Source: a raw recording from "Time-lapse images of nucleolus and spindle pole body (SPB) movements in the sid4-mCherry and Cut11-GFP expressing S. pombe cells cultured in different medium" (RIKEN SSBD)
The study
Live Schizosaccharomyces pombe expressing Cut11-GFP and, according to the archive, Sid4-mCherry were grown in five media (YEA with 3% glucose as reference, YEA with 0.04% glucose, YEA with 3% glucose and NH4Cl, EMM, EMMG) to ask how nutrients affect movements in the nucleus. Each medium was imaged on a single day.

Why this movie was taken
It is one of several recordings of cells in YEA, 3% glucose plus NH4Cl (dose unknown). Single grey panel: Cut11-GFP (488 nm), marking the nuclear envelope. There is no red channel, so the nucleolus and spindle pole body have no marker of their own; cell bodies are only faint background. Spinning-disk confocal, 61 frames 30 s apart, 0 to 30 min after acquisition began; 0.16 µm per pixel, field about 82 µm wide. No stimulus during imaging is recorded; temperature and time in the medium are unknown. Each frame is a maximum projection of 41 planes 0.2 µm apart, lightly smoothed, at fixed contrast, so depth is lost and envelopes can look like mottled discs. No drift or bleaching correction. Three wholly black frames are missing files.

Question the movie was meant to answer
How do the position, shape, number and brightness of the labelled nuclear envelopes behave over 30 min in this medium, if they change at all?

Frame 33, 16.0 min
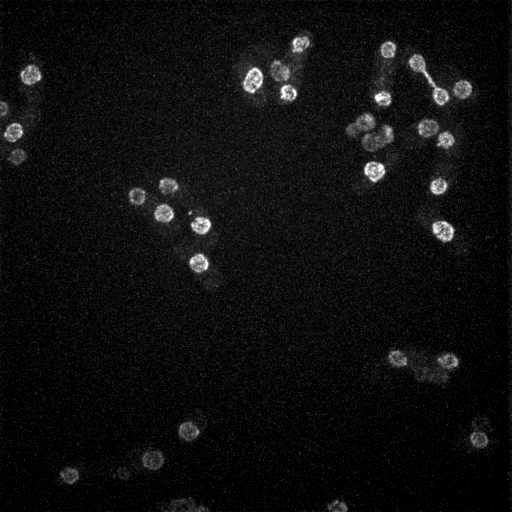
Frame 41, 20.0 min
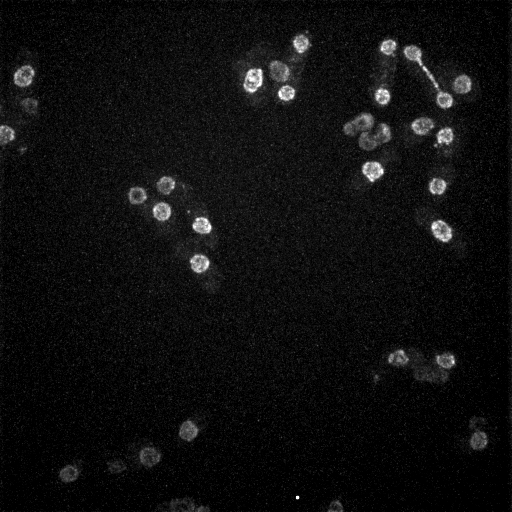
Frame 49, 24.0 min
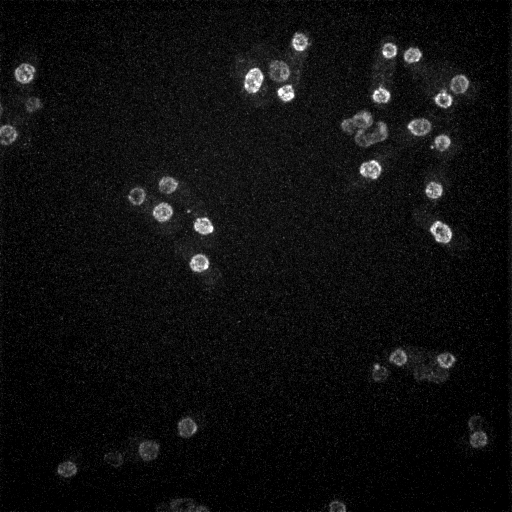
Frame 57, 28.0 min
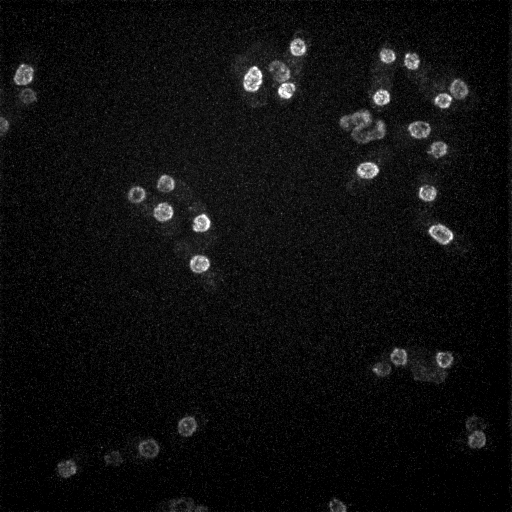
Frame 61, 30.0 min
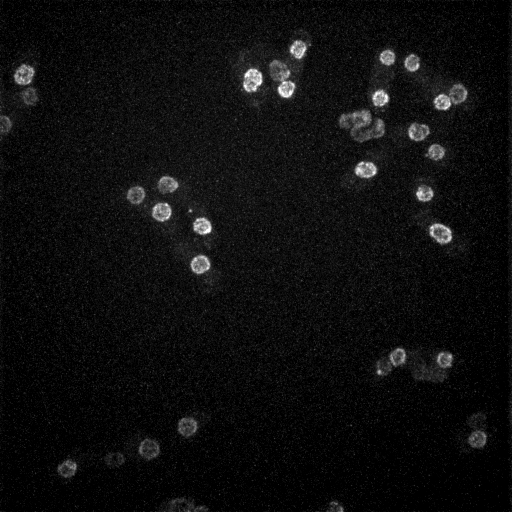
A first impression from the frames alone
A daughter nucleus becomes a teardrop pointing at its sister during a late approach. Seen: long after the bridge has gone, the pair closes from about 8.4 to 6.5 µm over 24-30 min. The upper daughter does most of the moving at 25.5-27 min and has a tip toward its sister at 26-27 min, then rounds up. Established: microtubules and actin cables can move fission yeast nuclei in interphase. Inference: the tip at the front suggests a local pull or a tether not visible with Cut11, perhaps a membrane strand lacking pores, rather than passive relaxation.

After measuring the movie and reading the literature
Daughter nucleus briefly points and moves toward sister
In one of seven measurable young yeast nuclei, a daughter drew out a short point toward its sister well after division, slid most of a micrometre that way in under two minutes and rounded up again; the cause was not imaged, but ordinary repositioning of the nucleus by cell filaments would explain it.

The event is real, and it is one nucleus. Of seven measurable late daughter nuclei in four pairs of this movie, one drew out a point toward its sister and then stayed closer; a sustained point toward the sister occurred in two. In pair A the nuclei sit 8.2-8.5 µm apart from 20 to 25 min, long after the bright bridge beads have gone, then close to 7.0 µm by 27 min and 6.45 µm by 30 min. The upper nucleus's front edge jumps about 1 µm in 30 s, its rear follows, and the front recoils about 0.6 µm as it rounds up. The teardrop lasts two clear frames, with tip-to-median radius 1.40 and 1.41 against 1.04-1.20 in the preceding ten minutes; other segmentations give 1.32-1.33 or keep one frame only.

Drift, missing frames and movement of the cell do not account for it. The maximum projection could: a nucleus already pointed might rotate into view, faking the shape change, but not the advance of the rear edge. Averaging across frames was used only to show the cell body. The raw z-stack was not available. The lower sister's part is uncertain because another nucleus overlaps it late.

The cause is untested. There is no marker for microtubules, actin, spindle pole body or membrane without pores, and no perturbation. The reader's tether or local pull is not excluded, but several measurements go against a tether. The distance was flat for minutes before the burst. Pair B closed from 7.9 to 6.5 µm with both nuclei round. Pair D's point came with a small forward shift that reversed. Pointed frames overall aimed toward and away from the sister equally, three and three of 175. Other measurements weaken any claim of recurrence: the single candidate in another movie is visible by eye but weak by index and without measured approach, so the full event repeats in none of five movies opened.

The plainest account is known nuclear positioning by microtubules with elastic deformation of the envelope, which a review describes as strongest near the spindle pole body; the same effect is summarised in PMC8015250. The division site nucleates its own microtubules during cytokinesis. The reported actin-dependent movement is some fifty times slower and aimed at growing tips. A sharp front fits a pull better than a push, so the direction of force is open.

No paper accompanies the record and none was found. What remains new is only the timing and direction in one nucleus. Tubulin and spindle pole body markers in 3D through late cytokinesis would decide it.

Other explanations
1) Pore-poor membrane tether between sisters, about 8%. For: tip faces the sister within 18 deg. Against: no bright bridge bead from f33 (faint specks only), distance flat for minutes then a burst, pair B approaches without a tip, and pointed frames overall are 3 toward and 3 away. A septum is expected by this time (established knowledge; not visible here).
2) Actin cable, ER or division-ring pull, about 12%. For: microtubule-independent nuclear movement exists. Against: the published form is aimed at growing tips and is about 11 nm/min (computed from 65 nm/min being about six times faster), versus about 0.5 µm/min here. Faster pulls of another kind are not excluded.
3) Projection: rotation in depth of a nucleus that was already pointed, about 10% for the shape alone. It could make the teardrop appear and vanish, but not the rear edge's advance of about 0.8 µm. Tilt as the cause of the approach, under 5%: needs about 40 deg (my calculation), while outline and nuclear size are steady.
4) Leftover bridge bead at the tip, about 3% for pair A: tip brightness 0.71-0.77 of nuclear level at f54-55. In pair D it reaches 1.21, so a bead may contribute there.

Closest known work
Nearest opened: PMC6829894 (passages), a review: microtubules move the nucleus, envelope fluctuations are larger near the SPB, deformation recovers elastically. Same: brief, local, reversible deformation linked to nuclear movement. Differs: interphase or displaced nuclei. Left as new: only the timing (late after division) and direction (toward the sister) in one nucleus. PMC8015250 (opened, passages): summarises Tran et al. 2001 on microtubule-dependent SPB oscillation and envelope deformation, and reports slow actin-cable-dependent movement to growing tips; slower and differently aimed than here. PMC2989437 (opened, passages): division-site microtubules during cytokinesis; no nuclear shape in the passages read. PMC6468777 (opened, passages): post-anaphase arrays keep the ring in the middle; no nuclear shape. PMC10112971 (opened, passages): microtubule pushing places the nucleus. PMC1993828 (not opened, abstract): vesicle-like mechanics of the mitotic nucleus. Tran et al. 2001 (PMC2169469) was not opened; Hagan and Yanagida 1997 is recalled, not checked.

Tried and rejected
First crop missed the upper daughter. Automatic tip counts over all nuclei mostly flag bridges, beads and touching nuclei, and missed the target because they require an edge asymmetry of at least 2 px (1.4 and 1.9 px at f54-55); rates not used. Directional test: 6 of 175 nucleus-frames passed, 3 toward and 3 away, five of the six in pair D; no support for a directional rule. Interphase nucleus 'E' merged two nuclei in a check, so the leftward point seen by eye at 16-19 min is unquantified; it suggests points are not confined to daughters. Field6 pair P1 tracking unreliable for the lower sister and before f32. Edge script stopped at pair C, so C has no edge data. One impossible rear-edge value for D at f40 (-0.47) ignored.

